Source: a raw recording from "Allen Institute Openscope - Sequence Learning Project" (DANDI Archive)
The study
Head-fixed mice on a running wheel passively watch three 2 s greyscale natural movie clips (A, B, C) while two-photon imaging covers four visual cortical areas at two depths each. Random-order sessions come before and after training on fixed A-B-C, to ask whether cortical neurons come to predict a learned sequence.

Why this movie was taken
It is one of many recordings, from a random-order session with no earlier training on record, and was not chosen for its content. Awake male mouse 683238 (99 days; Cux2-CreERT2;Camk2a-tTA;Ai93), posteromedial visual cortex (PM), 279 µm deep, 39 min into the session. GCaMP6f in upper-layer excitatory neurons brightens when a cell fires. Left: fluorescence. Right: dF/F against each pixel's median in this clip, 0 (black) to +58% (white). Flickering speckle is noise. 142 frames over 59.32 s, about 0.42 s apart, each averaging 4 raw frames; 1.21 µm per pixel; motion-corrected, cropped, shrunk and smoothed, so brief events are blurred. Running speed 0 throughout. Clips or grey screen change every 2 s (A from -1.2 s, C 0.8, B 2.8, A 4.8, grey 6.8 and so on; grey also at 16.8, 20.8 and 54.9 s).

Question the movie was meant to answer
Which cells, if any, change brightness, when, and does this relate to the clip or grey screen shown?

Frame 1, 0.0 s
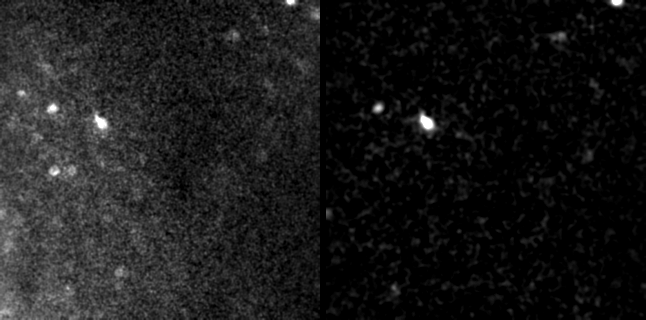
Layer 2/3 excitatory neurons in area PM, a higher visual area, receive drive from V1, thalamus and other cortical areas, and recurrent excitation and local inhibition shape which of them fire. Spikes open voltage-gated calcium channels, and calcium binding makes GCaMP6f brighten. In other work the signal rises within tens of milliseconds and fades over several hundred, so it outlasts the spikes that caused it. Upper-layer cells typically fire sparsely. The experiment asks whether such cells follow particular clips or come to predict their order; with no prior training on record, this session is a baseline.

Clip A has been on for 1.2 s and the mouse is still. Activity is sparse: two cells are strongly above their own medians, one at the field's edge and one whose tapered end is probably the base of a dendrite. A close neighbour of the tapered cell is more moderately raised. A nearby side-by-side pair is visible in raw fluorescence yet dark in dF/F, so these cells are near their usual level, their visibility reflecting resting calcium or indicator content. Most of the tissue is quiet or too dim to judge. The active cells may be responding to A, but spontaneous firing or calcium left from before A remains possible; only repeats can separate these.

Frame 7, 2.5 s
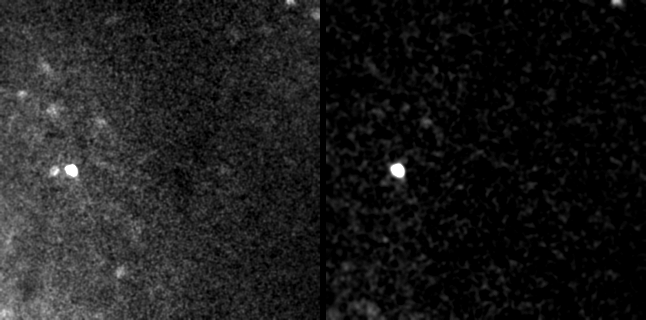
PM's active set changes as clip A gives way to C. The tapered cell and its neighbour were already dimming by 0.4 s, before C began, and faded over about a second, as expected when firing slows or stops and calcium is pumped out. The cell at the field's edge also dims at 0.8 s but climbs back to saturation by 1.7 s, within C, and is falling again at 2.5 s, so it probably fired twice. A third cell, deeper into the dim tissue, brightened at 0.8 s and was nearly gone by 1.7 s. Its rise falls too close to the switch to assign to either clip.

The strongest event is in one member of the side-by-side pair, which jumped between 1.3 and 1.7 s, at least half a second into C, and still saturates the dF/F scale at 2.5 s. That persistence suggests a burst or continued spiking, though saturation hides the time course. Its partner stayed near its own median, so the drive is cell-specific rather than local. The delay would fit a feature late in C, but one presentation cannot exclude spontaneous firing.

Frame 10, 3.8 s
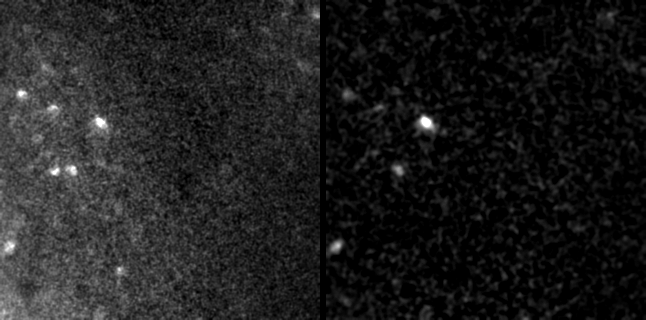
PM's active set turns over again as B replaces C at 2.8 s. The strongly active member of the side-by-side pair still saturates at 2.9 s, shrinks slightly by 3.4 s and has fallen to about 30% dF/F at 3.8 s, so its firing has probably slowed or stopped and calcium is being cleared. That timing fits drive tied to C, but a burst ending on its own would look similar. Its partner again stays near its median.

The tapered cell that fired in A now fires again. Weakly raised through late C, it jumps back to saturation between 3.4 and 3.8 s, about a second into B, which probably reflects a fresh burst. Strong activity in both A and B means that it either responds to features shared by the clips or fires independently of them. Its early neighbour also returns modestly at 3.4 s and is about half as bright by 3.8 s. A cell at the field's edge flickers faintly at 2.9 s, then rises clearly by 3.8 s. These staggered onsets suggest responses to different moments in B rather than a shared response to the switch, though spontaneous firing remains possible until B repeats.

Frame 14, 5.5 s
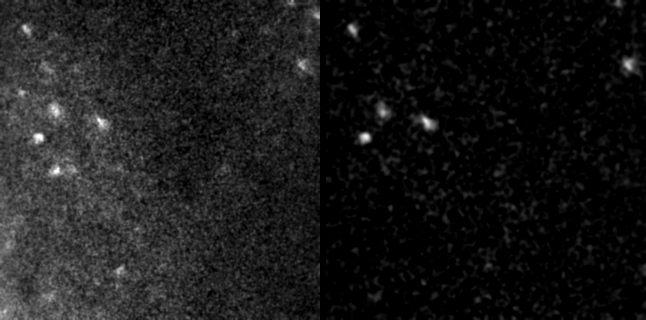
PM's active set turns over again around the return of clip A at 4.8 s, but not all at the switch. The tapered cell peaks near 4.2 s and dims by 5.0 s, so its firing probably slowed before A began. At 5.5 s its signal is slightly broader, perhaps from renewed firing or an overlapping neighbour. The active member of the side-by-side pair is only weakly raised at 4.6 s and reaches its median by about 5.5 s, well over two seconds after it left saturation began to fade, so calcium clearance after this burst is gradual. The edge cell that rose at 3.8 s has largely faded by 4.2 s.

Another nearby cell jumps between 4.2 and 4.6 s, so its drive began before A; it is brightest at 5.0 s. Two widely separated cells rise clearly at 5.0 s, too close to the switch to assign to either clip, and one strengthens slightly by 5.5 s. A cell partly overlapping the early neighbour's place brightens only at 5.5 s, within A. A is now 0.7 s old, short of the phase seen at the movie's start, so its repeat is not yet a test of reproducibility.

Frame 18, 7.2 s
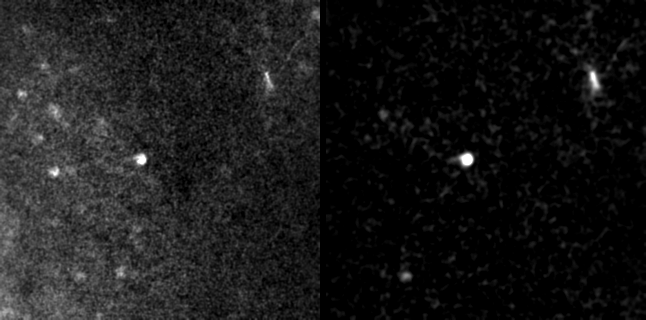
PM's clip-A population fades in stages, and two new signals emerge around the change to grey at 6.8 s. The tapered cell, already active at 5.5 s, peaks at 5.9 s, then falls sharply by 6.3 s, and several other active cells dim before A ends, so grey did not start the decline. One does not follow them: the cell overlapping the early neighbour's place holds near 30% dF/F until 6.7 s and halves only by 7.2 s, in grey.

A round soma with a short process, probably a proximal dendrite, jumps between 6.3 and 6.7 s and saturates at 7.2 s, suggesting continued spiking. It is the same soma that rose at 0.8 s, also as A ended. Both rises come about 2 s after A began, so a feature late in A or A's offset may drive it, though two cases prove little and frame averaging leaves the switch unresolved.

A narrow process near the field's far side brightens in parallel, with a fine line beyond it by 7.2 s. It is probably the dendrite of a neuron whose soma lies out of plane, carrying spike-driven or synaptic calcium, although slight axial movement could also expose it. Another soma rises modestly only in grey.

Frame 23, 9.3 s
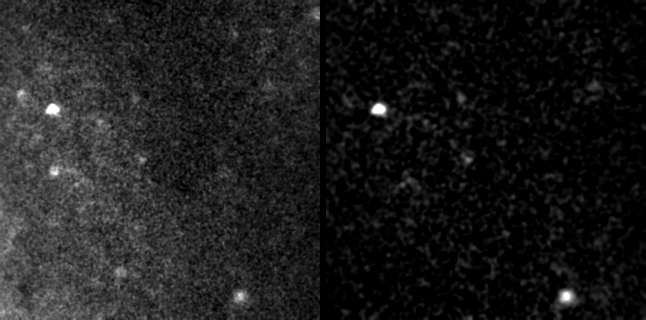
PM's activity narrows to a few sites during grey, then two well-separated neurons switch on as clip A returns at 8.8 s. Both jump to saturation between 8.8 and 9.3 s, soon enough for rapid visual drive after a blank screen, though chance firing remains possible. One is the tapered cell's early neighbour, which was also active during A at 0.0 s, but later in the clip. The cell that overlaps it was already raised at 8.0 s, in grey; the new signal is centred about 7 µm away, so two cells probably share this spot.

The round soma stays saturated to about 8.0 s, then fades to a weak signal by 9.3 s. That long plateau probably means firing continued into grey, as an off-response or self-sustained activity. A cell near the field's edge rises modestly from 8.4 to 8.8 s, so grey does not abolish firing.

The narrow dendrite-like process dims sharply at 7.6 s, partly returns at 8.0 s and then fades. Because the soma's short process and the fine line vanish at the same moment, axial movement may contribute to their visibility at 7.2 s, although the steady brightness of the side-by-side partner gives no sign of it.

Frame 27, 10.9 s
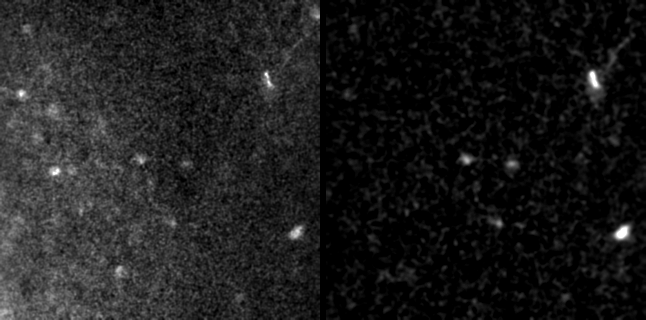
PM neurons that fired at the onset of A at 8.8 s fade, and a different set becomes active around the switch to C at 10.8 s. The early neighbour drops sharply by 9.7 s and is nearly back to its median at 10.1 s, fitting a short burst. The other onset cell fades more slowly and is still modestly raised at 10.5 s, so it probably fired longer. At 10.1 s PM is almost silent apart from this cell and a small rise in the tapered cell.

Several separated sites rise at 10.5 s, late in A. By 10.9 s a cell near the far edge saturates, two mid-field cells are modestly raised, and one early riser is already fading, so no single shared drive explains them. One of the mid-field cells is the round soma, rising for the third time about 2 s after A began. What followed A was C twice and grey once, so a feature late in A, or A's offset, fits better than the incoming stimulus.

The narrow dendrite-like process and fine line return, probably the same ones as at 7.2 s. A diffuse glow at the process's base brightens with it, fitting an out-of-focus soma and calcium entry, though axial movement may contribute. Both appearances begin late in A, so a clip feature is as plausible as anticipation.

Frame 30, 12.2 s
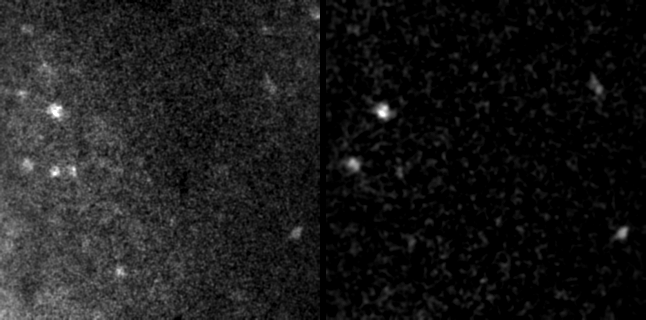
Activity in PM passes from the neurons that fired around the last switch to two cells within clip C, which began at 10.8 s. The mid-field cells fade sharply by 11.4 s and are near their medians by 11.8 s. The far-edge cell stays bright at 11.4 s and then declines gradually, so it probably fired more, or longer, before calcium clearance took over.

In the brighter tissue, one soma rises by 11.4 s and climbs through 12.2 s. This ramp suggests repeated spiking that adds calcium faster than it is cleared, rather than one brief burst. A neighbour shows a trace at 11.4 s but becomes clearly active only at 12.2 s, so the two do not share a simple onset response. The responsive member of the side-by-side pair also starts to rise weakly, to about 10% dF/F at 12.2 s. It is 1.4 s into C, the clip in which it fired strongly before, and it had not risen in between, but this signal is small.

The fine line vanishes by 11.4 s, while the dendrite-like process gives way to a compact signal near its base by 11.8 s. Slower calcium clearance in a soma than in thin dendrites could explain this, but so could axial movement.

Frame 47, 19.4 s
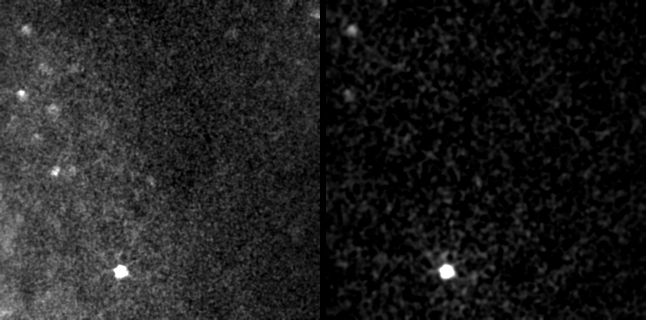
PM keeps swapping small sets of active cells and then, in clip B at 15.6 s, shows its largest joint activation so far. The responsive member of the side-by-side pair climbs to about 23% dF/F at 12.6 s, 1.8 s into C, and is at its median by 13.5 s, while its partner stays flat; both of its responses so far come in C. The ramping cell and its neighbour largely decay by 13.5 s.

After B starts at 14.8 s, separated cells rise from 15.1 s and at least six are raised together at 15.6 s, most of them fading by 16.4 s, which fits drive by one part of B. A near-edge cell in this group rises at 11.4, 13.0, 15.1 and 19.4 s, each within about 0.6 s of a clip onset, so it may signal onsets, though it misses others. The far-edge cell instead returns at 14.7 s, late in A, and at 18.1 s, in grey. A mid-field cell saturates or nearly so from 17.7 to 18.5 s, in grey, and is a trace by 19.4 s, so it sustains spontaneous or internally driven firing.

At 19.4 s, about 0.6 s into the next B, another soma saturates with faint processes, probably dendrites. It was modestly raised at 16.8 s but quiet at 18.1 s, so this is fresh firing.

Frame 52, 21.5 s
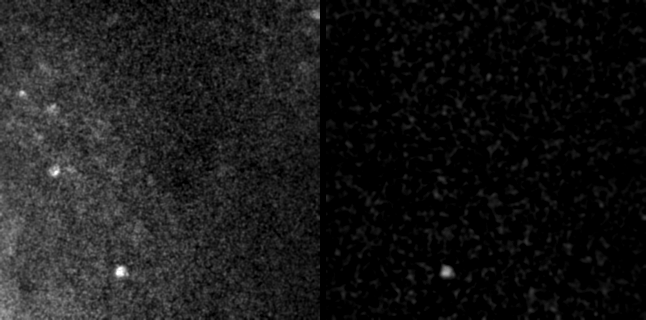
PM neurons fire in a staggered group during this clip, then nearly all fall quiet as it gives way to grey at 20.8 s. The bright soma saturates through 20.6 s: its signal shrinks slightly at 20.2 s and broadens again at 20.6 s, with faint processes near the noise, so a second burst is likely. It is clearly fading at 21.0 s and only moderately raised at 21.5 s, consistent with calcium being cleared once firing slows.

About a second into the clip, a far-edge cell and a small cell across the field jump between 19.4 and 19.8 s. The small cell fades to a weak signal by 20.2 s, suggesting a brief burst, while the far-edge cell peaks then and is a trace by 21.0 s. A neighbour of the small cell rises modestly and fades similarly.

Most of these declines began before grey, so grey did not cause them. No new cell switches on in its first 0.7 s, so firing at clip offset is not a general rule here.

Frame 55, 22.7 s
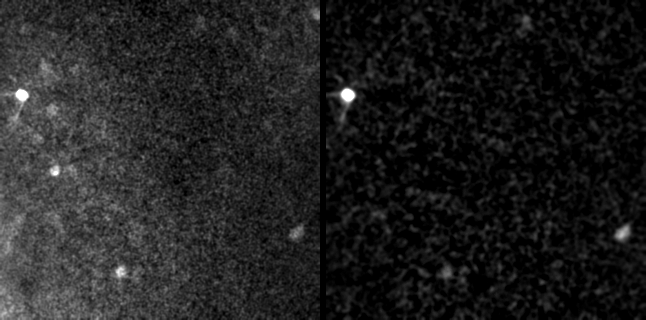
PM stays almost silent through the rest of grey, then two widely separated neurons switch on at its end. The formerly saturated soma decays to a trace by 22.3 s without any new burst, as expected when clearance outpaces calcium entry. Between 22.3 and 22.7 s a cell near the field's edge, close to its median until then, jumps to saturation, and two thin processes, probably proximal dendrites, light up with it. Known from other work, back-propagating spikes open calcium channels in layer 2/3 dendrites [PMC8979587], so a strong burst would explain soma and processes brightening together.

A second cell, at the far edge, rises moderately in the same frame. Clip C starts at 22.8 s, and frame averaging leaves late grey and clip onset unresolved. The background also lifts across the field. Smaller lifts followed the earlier changes from grey at 9.3 and 19.4 s and faded before those clips ended, so activity in the surrounding neuropil is a likelier source than steady screen light. Visual onset drive, spontaneous firing and anticipation all remain possible for the two cells.

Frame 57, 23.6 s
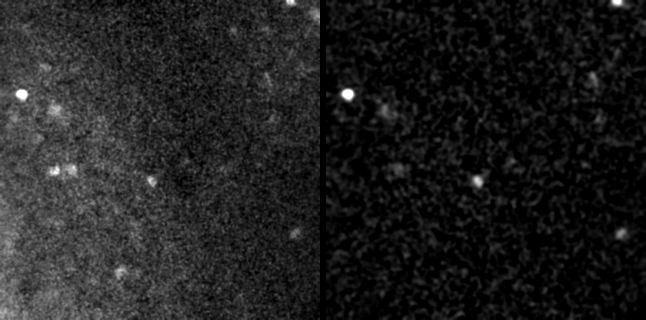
About 0.8 s into clip C, PM recruits a second, staggered set of neurons while the cells active at its onset begin to wind down. The saturated cell's processes disappear by 23.1 s and its soma signal shrinks slightly, so its firing has probably eased. In other work, thin dendrites clear calcium faster than somata because of their high surface-to-volume ratio, though axial movement could also hide them. The far-edge cell stays moderately raised at 23.1 s and is slightly dimmer at 23.6 s.

Between 23.1 and 23.6 s, a mid-field cell jumps and the cell at the field's border that was active in the first seconds saturates. A soma near the saturated cell and the responsive member of the side-by-side pair rise only weakly, while the pair's partner again does not. This is the third C. The border cell fired at this phase of the first C but not the second, and the mid-field cell in neither, so for both the link to C is weak. The pair member rose in both, which makes its weak signal now more telling.

A faint dendrite-like process also appears, probably the one seen before. Its mid-clip return weakens any link to upcoming switches.

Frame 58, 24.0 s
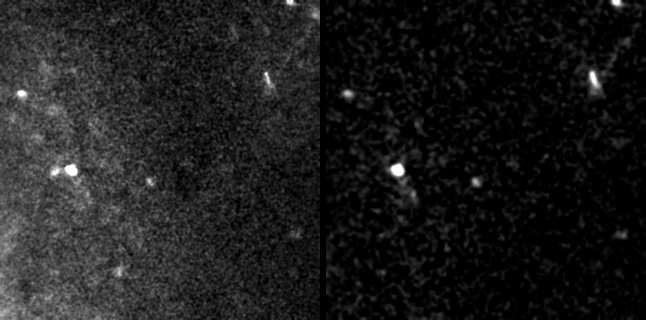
PM's activity shifts again about 1.2 s into clip C. The previously responsive member of the side-by-side pair, at about 17% dF/F at 23.6 s, now saturates, so a strong burst has probably begun. A faint trail with a brighter spot lights up beside its soma, perhaps a dendrite invaded by back-propagating spikes, though a dim neighbour could also explain it. The pair's partner again stays near its median. This cell has now risen in all three presentations of C, strongly in the first and third and weakly in the second, each time from about 0.6 s or more after the clip began. None of ten other presentations, of A, B or grey, started a rise. A trigger in the later part of C is now much the likeliest cause.

The dendrite-like process brightens sharply along with the glow at its base, fitting calcium entry into one neuron, although axial movement may contribute. It peaks well before the next switch, further weakening the anticipation reading.

Meanwhile, the onset cell near the edge falls steeply from saturation, its weakly active neighbour fades out, and the mid-field and far-edge cells dim as their firing eases. The cell at the border still saturates, so the decline is not shared by all.

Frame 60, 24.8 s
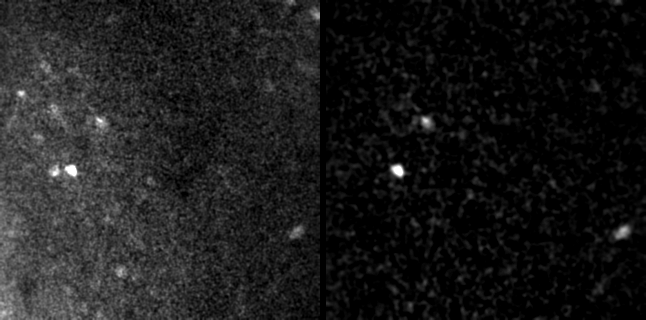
Most of PM's mid-clip set winds down, and two separated neurons rise as the next switch arrives at 24.8 s. The active member of the side-by-side pair still saturates, with a slightly smaller signal, so its firing may be easing; its partner stays near its median. The border cell drops from saturation to a trace by 24.4 s, and the mid-field cell fades too, fitting bursts that ended before the switch.

The dendrite-like process vanishes by 24.4 s, leaving a compact glow at its base that decays to a trace by 24.8 s, the same order as around 11.4 s. That fits thin dendrites clearing calcium faster than a soma, but the trail beside the pair disappears in the same frame, so axial movement probably contributes.

The far-edge cell, nearly quiet at 24.4 s, rises again, and a cell near the pair joins it. Frame averaging cannot separate late-clip firing from onset drive, and the far-edge cell's earlier firing in grey keeps spontaneous activity possible.

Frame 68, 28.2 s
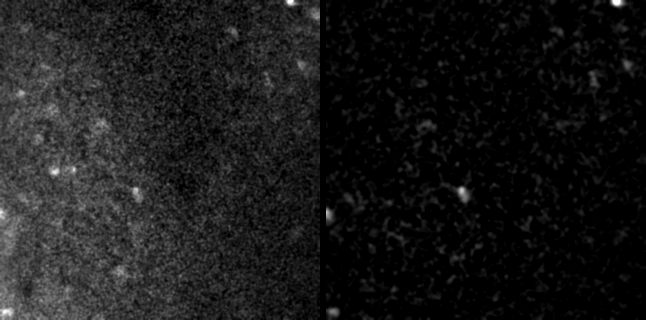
PM shifts again across the switches at 24.8 s, where C repeats, and 26.8 s, where A begins. The active member of the side-by-side pair drops to about 31% dF/F by 25.2 s, rebounds to 40% at 25.7 s, 0.9 s into the second C, and is near its median by 27.3 s. The rebound probably means renewed but much weaker firing in the repeat, though it overlaps the earlier decay. Its partner again shows no clear rise.

The far-edge cell nearly reaches its median at 26.1 s, then jumps at 26.5 s, just before the switch, and fades to a trace by 27.8 s. Several of its rises now fall near switches, some perhaps just after them, but its firing in mid-grey at 18.1 s argues against a fixed anticipatory signal.

The tapered cell jumps to 40% at 27.3 s. About a second into A, the border cell brightens and saturates by 28.2 s, while a neighbour is already fading, and a mid-field cell strengthens from 27.8 to 28.2 s. Another at the opposite edge appears only at 28.2 s; it was weakly raised at 0.4 and 10.5 s, also late in A, so it may follow that clip. Such staggering fits responses to different moments in A, though spontaneous firing remains possible.

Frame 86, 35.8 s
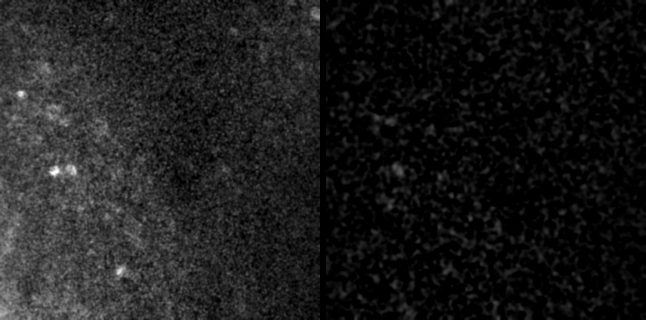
PM's mid-clip group shuts down, and after a near-silent spell clip C at 30.8 s recruits several cells, the responsive member of the side-by-side pair among them. The border cell fires again in B near 29.9 s and fades by 30.7 s. At 31.1 s, 0.3 s into C, one far-side cell saturates and three others rise with it, which fits onset drive.

The pair member is still at its median then, rises at 31.6 s, nearly saturates at 32.0 s, dips, and peaks again at 32.8 s as the clip ends, so it probably fired two bursts. It returns to its median by 34.5 s, and its partner stays flat. It has now signalled in all five presentations of C, though the fourth was only a rebound, and started no rise in A, B or grey. Visual drive by the later part of C is strongly supported.

A corner cell saturates by 32.4 s, 1.6 s into C and before B begins at 32.8 s, so B's onset did not cause it; another far-side cell climbs through the switch and peaks at 33.2 s. Both are quiet by 34.5 s. The soma that saturated in B at 19.4 s rises modestly late in this B. At 35.8 s, a second into the next C, PM is almost quiet, but the pair member is again weakly raised at 15%.

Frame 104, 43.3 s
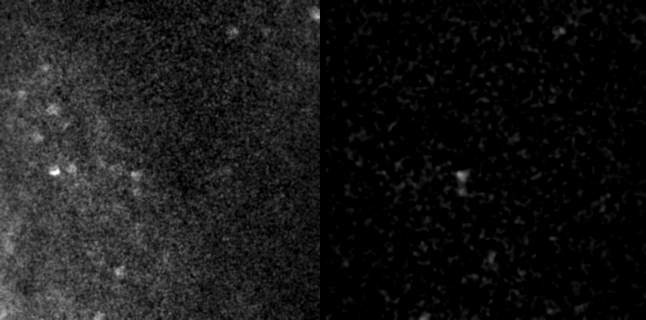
PM stays mostly quiet across several clip changes, but its clip-linked cells keep their timing. The responsive member of the side-by-side pair climbs to 28% dF/F at 36.6 s, 1.8 s into C, and is near its median by 37.4 s. It stays silent through the next two presentations of A, then reaches only about 15% at 42.5 s, 1.6 s into the next C. Selectivity for C holds while the response weakens. Such changes in strength with stable timing are known from V1, where responses to natural movies are sparse episodes whose gain varies across weeks [PMC8397750]; here the change takes seconds, and arousal or adaptation could cause it.

Sites near the borders are modestly raised at 37.0 s, just after a switch, and mostly fade by 38.3 s. The mid-field cell that fired in A at 28.2 s fires again at 40.0 s, 1.2 s into A, nearly the same phase. Another mid-field cell flares at 41.7 s, and a border cell at 42.1 s that is much weaker by 43.3 s, as expected for bursts followed by calcium clearance. At 43.3 s, 0.5 s into the next A, a soma brightens with a smaller spot beside it. The spot lies at the place of the A-phase cell, so it is more likely a second cell than a proximal dendrite.

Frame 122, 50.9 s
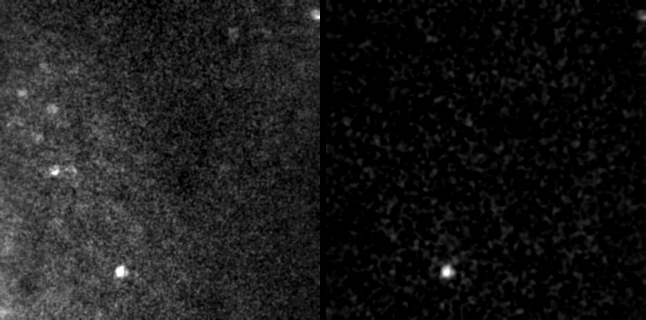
PM keeps firing through small, changing sets of neurons, and several recur at the same phase of the same clip. The small spot beside the mid-field soma brightens to about 49% dF/F at 44.2 s while the soma fades, then disappears by 45.0 s. It has now fired 1.2-1.4 s into A at 28.2, 40.0 and 44.2 s, so it is a separate cell and a candidate for drive by A, although it missed other presentations.

A near-edge cell saturates at 45.4 s, 0.5 s into B, approaches its median by 46.7 s and rises again modestly at 48.4 s, suggesting two episodes of firing. Two cells near the field's border saturate at 47.1 s, just after C begins. One is weak by 48.0 s while the other stays bright to 48.4 s, so it probably fired longer.

The responsive member of the side-by-side pair rises weakly from 47.5 s and jumps to about 38% at 48.8 s, 1.9 s into C, then falls within one frame; its partner again does not follow. Another C response, with B and A still ineffective, supports selectivity. At 50.5 s the soma that fired in B at 19.4 s nearly saturates, 1.6 s into B and before B repeats at 50.9 s, so its burst belongs to the clip rather than to the switch.

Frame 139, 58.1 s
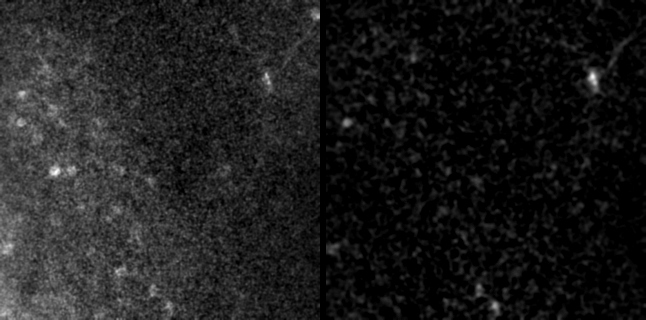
A PM neuron sustains a strong burst through the repeat of B, then scattered cells fire in C and around the change to grey. The soma that fired from 50.5 s is larger and brighter at 52.2 s, with short processes, probably proximal dendrites. It starts to fade as C replaces B at 52.9 s and is a trace by 54.7 s. Its strong firing has come only in B, so B may drive it, but most B presentations gave weak or no response. Two border cells also saturate between 51.3 and 51.7 s, within B.

In C, a mid-field cell saturates at 53.4 and 53.9 s, joined by a close neighbour at 53.9 s. The responsive member of the side-by-side pair stays silent throughout, its first clear failure in C, so its drive is not reliable.

PM is almost silent just before grey at 54.9 s, yet by 55.5 s a near-edge cell nearly saturates and others rise. Clip offset could drive this, but the 20.8 s grey recruited no such group, so spontaneous firing remains possible. By 56.8 s the near-edge cell fades as its close neighbour rises, so nearby cells fire separately.

At 58.1 s, about 1.2 s into C, the dendrite-like process and fine line return, again far from a switch. This further weakens anticipation, though axial movement may still contribute.

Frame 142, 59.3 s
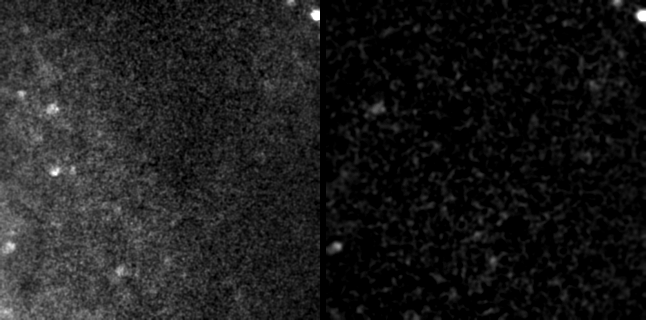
PM ends the recording as it has run throughout, with one small set of neurons fading while another fires. The fine line weakens by 58.5 s while the dendrite-like process stays bright. The process then falls to a trace by 58.9 s, fitting calcium clearance after a burst, though axial movement may contribute. Several weakly active cells also fade, and a mid-field cell rises only briefly at 58.5-58.9 s.

Two cells at opposite edges jump to saturation between 58.5 and 58.9 s, as C gives way to A. One falls steeply by 59.3 s, probably after a short burst, while the other stays saturated, suggesting longer firing. A neighbour of the saturated cell and a separate soma rise only at 59.3 s, about 0.4 s into A, late enough to be visually driven.

Frame averaging again leaves late-clip and onset firing unresolved for the edge cells. The side-by-side pair shows no clear rise even though C has just ended, so its responsive member has now missed two presentations in a row. Across this minute firing is sparse and cell-specific. That member is the clearest clip-selective cell, with rises that began only in C; for most other cells, attribution to clips needs many repeats.

